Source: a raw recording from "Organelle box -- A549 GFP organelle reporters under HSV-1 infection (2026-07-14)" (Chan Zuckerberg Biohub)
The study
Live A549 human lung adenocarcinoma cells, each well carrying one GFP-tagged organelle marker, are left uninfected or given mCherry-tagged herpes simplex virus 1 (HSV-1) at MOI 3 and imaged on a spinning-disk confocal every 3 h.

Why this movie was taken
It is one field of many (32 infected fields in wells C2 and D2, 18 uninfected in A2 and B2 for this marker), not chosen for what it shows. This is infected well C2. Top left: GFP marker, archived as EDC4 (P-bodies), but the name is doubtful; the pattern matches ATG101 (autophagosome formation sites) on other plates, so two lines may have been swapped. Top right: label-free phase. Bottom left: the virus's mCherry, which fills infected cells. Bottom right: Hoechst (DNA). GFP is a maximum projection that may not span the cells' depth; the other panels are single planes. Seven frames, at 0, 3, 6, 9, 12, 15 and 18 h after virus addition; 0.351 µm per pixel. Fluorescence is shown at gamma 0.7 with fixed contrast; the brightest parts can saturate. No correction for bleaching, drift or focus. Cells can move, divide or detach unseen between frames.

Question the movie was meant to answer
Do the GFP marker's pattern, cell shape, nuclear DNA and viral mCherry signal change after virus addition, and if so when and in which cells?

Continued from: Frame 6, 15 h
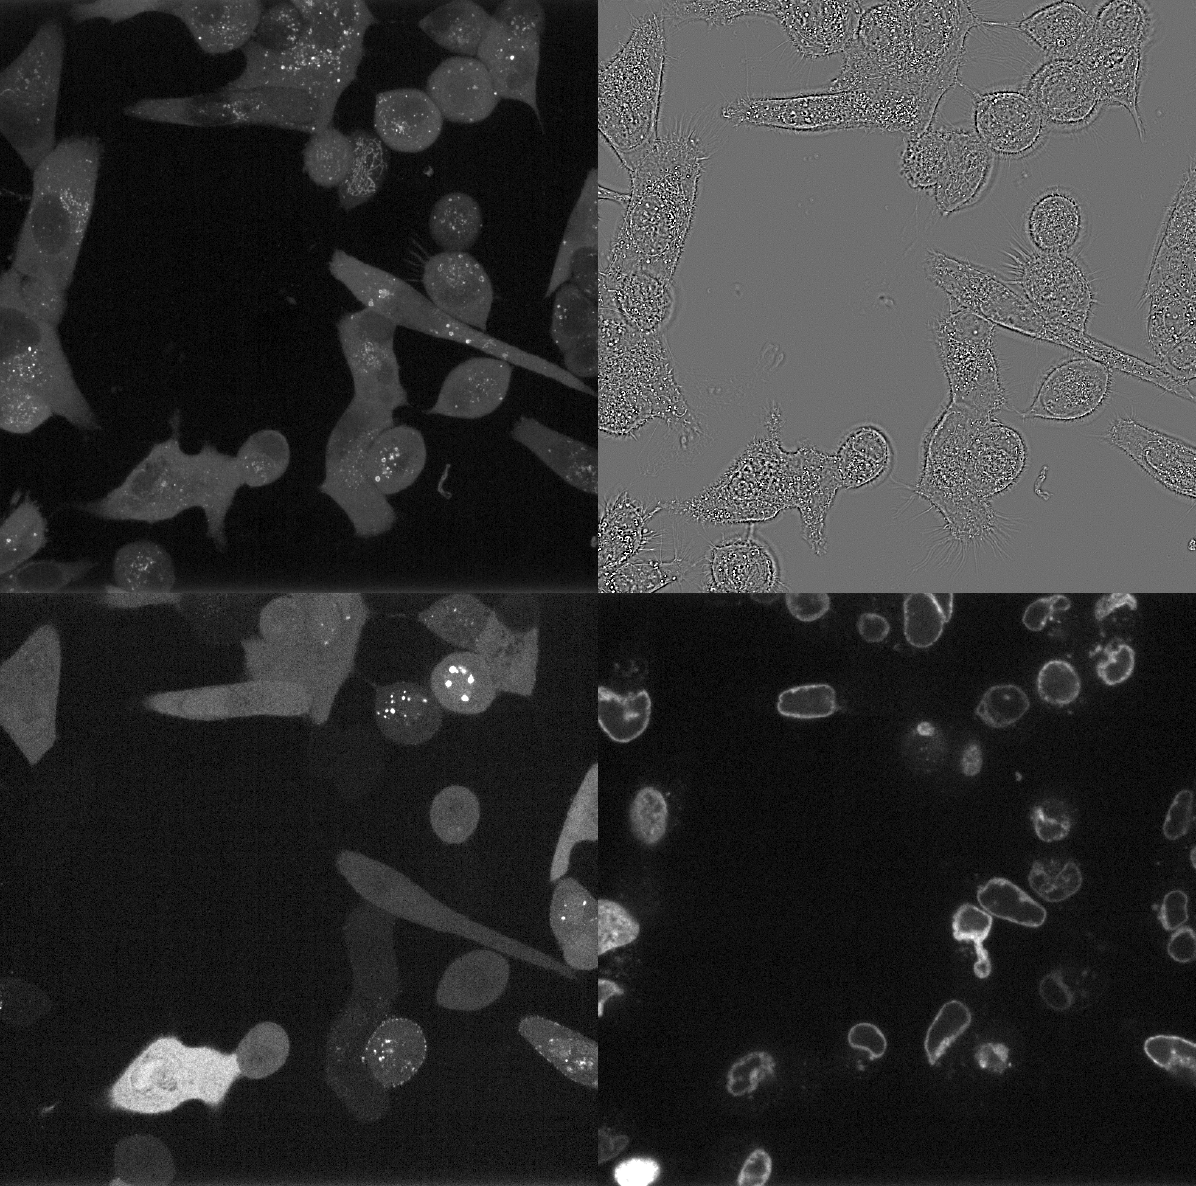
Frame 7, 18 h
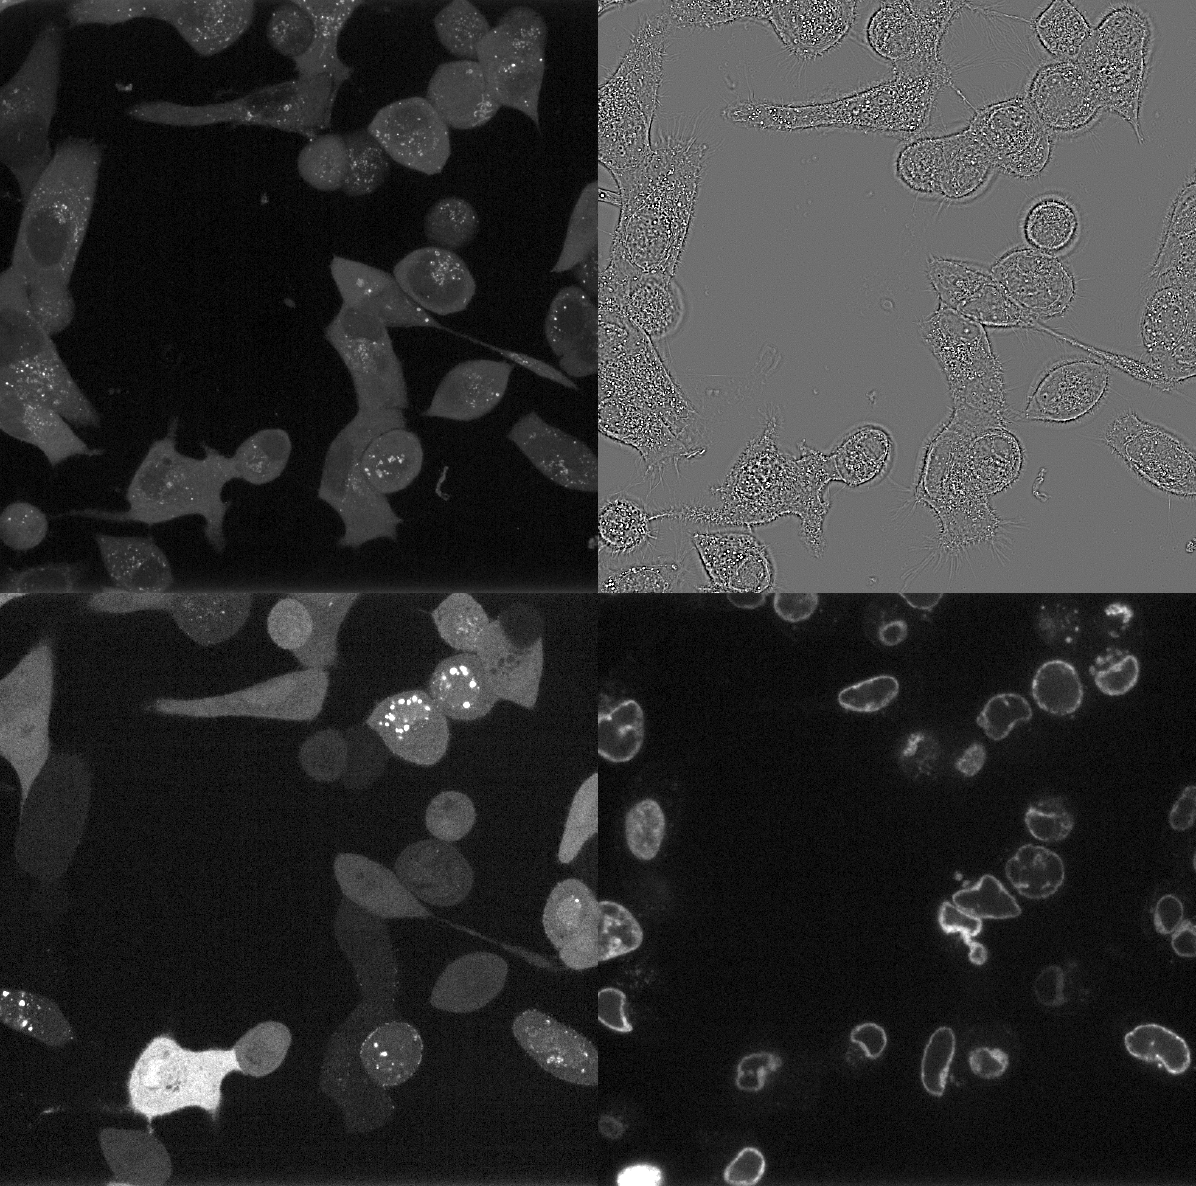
Productive infection now reaches nearly the whole field, including late cells that had held out: about nine in ten nuclei lie in mCherry-positive cells. The large gap-side cell shows faint mCherry while its chromatin is still textured, so here the reporter appears before visible chromatin displacement. The balled branched cell has broadened, gained dim mCherry and acquired a rimmed nucleus with open dark spaces, probably expanding replication compartments. Earlier punctate cells keep accumulating viral protein: one has more, larger mCherry puncta and a brighter cytoplasm.

The two lumpy cells beside the gap are now smooth and round with clearer mCherry, and the thread-like GFP network has given way to puncta, so that arrangement was transient; their nuclei remain abnormal.

The spindle cell's body has shortened, leaving a thin tail, while a rounded mCherry-positive cell near the bright triangular cell has respread. GFP puncta persist, and in one infected cell ring-shaped GFP bodies about 2 µm across, present since 0 h, are now irregular clumps. Rings would favour a membrane-associated marker such as ATG101, but do not settle it, and their early presence means infection did not create them. The GFP contrast between cytoplasm and nucleus has weakened since 0 h, unlike in uninfected fields, but rounding places cytoplasm over the nucleus in the projection and could explain it. Chromatin and mCherry therefore identify infected cells better than shape or GFP puncta.

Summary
HSV-1 takes over A549 nuclei in these cells one at a time rather than in a shared wave. In other work, viral replication compartments expand as host chromatin moves to the rim (PMC6832731); here displaced Hoechst and mCherry report that takeover indirectly. At 0 h the sheet was mostly flat, with no mCherry and a few nuclei already abnormal. By 3 h cells had begun retracting and rounding, before clear reporter signal. At 6 h three cells combined clear mCherry with cleared nuclear interiors, and three more were faintly positive. Nuclei in mCherry-positive cells then rose from about four in ten at 9 h to seven in ten at 12 h and nine in ten at 18 h, and many became rims around dark spaces. The triangular cell, positive at 6 h, became the brightest, while the large gap-side cell only turned faintly positive at 18 h. Onset can differ by more than 3 h between cells even at MOI 5 (PMC5671993); the wider spread here probably reflects dose, cell state or later spread between cells. GFP puncta persisted throughout, and many infected cells stayed attached to 18 h.

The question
The movie, with other fields of the experiment, answers most of it. Viral mCherry appears by 6 h in a few cells and rises in nearly all by 18 h; two uninfected fields show none. Hoechst shifts from texture to rim, clearest in the rounded cell (3–6 h), the triangular cell (6–9 h) and the spindle cell (9–12 h), and the two uninfected fields show no such shift. Cells cover about 69% of the field at 0 h, 52% at 6 h and 37% at 18 h. Two other infected fields also shrink, while the two uninfected fields fill in, so retraction goes with infection as a population response; for a single cell, shape comes before clear mCherry, can reverse and does not mark stage. GFP puncta keep a similar density per covered area in infected and uninfected fields. GFP contrast between cytoplasm and nucleus weakens only in infected fields, which rounding may explain. The marker's doubtful identity and possibly incomplete depth leave subtle effects untested.

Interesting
First, mCherry follows two patterns. Some cells form bright puncta at or soon after onset, mostly inside the nucleus, and two of them also have beaded margins from 9 h, whereas the far brighter triangular cell stays mostly diffuse through 18 h, so reporter abundance alone does not explain puncta. They may mark assembly or aggregation; some fluorescent tags on the capsid protein VP26 make nuclear aggregates (PMC3432071), but the tag here is unknown. I am confident of the difference, not its cause; staining for capsid and late proteins, plus electron microscopy, would test it.

Second, reporter and chromatin do not keep a fixed order. One round cell's nucleus had cleared around a remnant at 12 h with no detectable mCherry, then was punctate and positive at 15 h, while the large gap-side cell was faintly positive with textured chromatin at 18 h. Expression and genome replication may be variably coupled, but focal plane and reporter maturation make this only moderately certain. Imaging tagged ICP8 with and without a viral polymerase inhibitor would test it.

Third, GFP formed threads in one gap-side cell at 15 h, between puncta at 12 h and at 18 h, as its mCherry first rose above background. This may be reversible stress remodelling or relocation to membranes; with one cell, confidence is low. Verifying the line, adding organelle markers and imaging every few minutes would help.

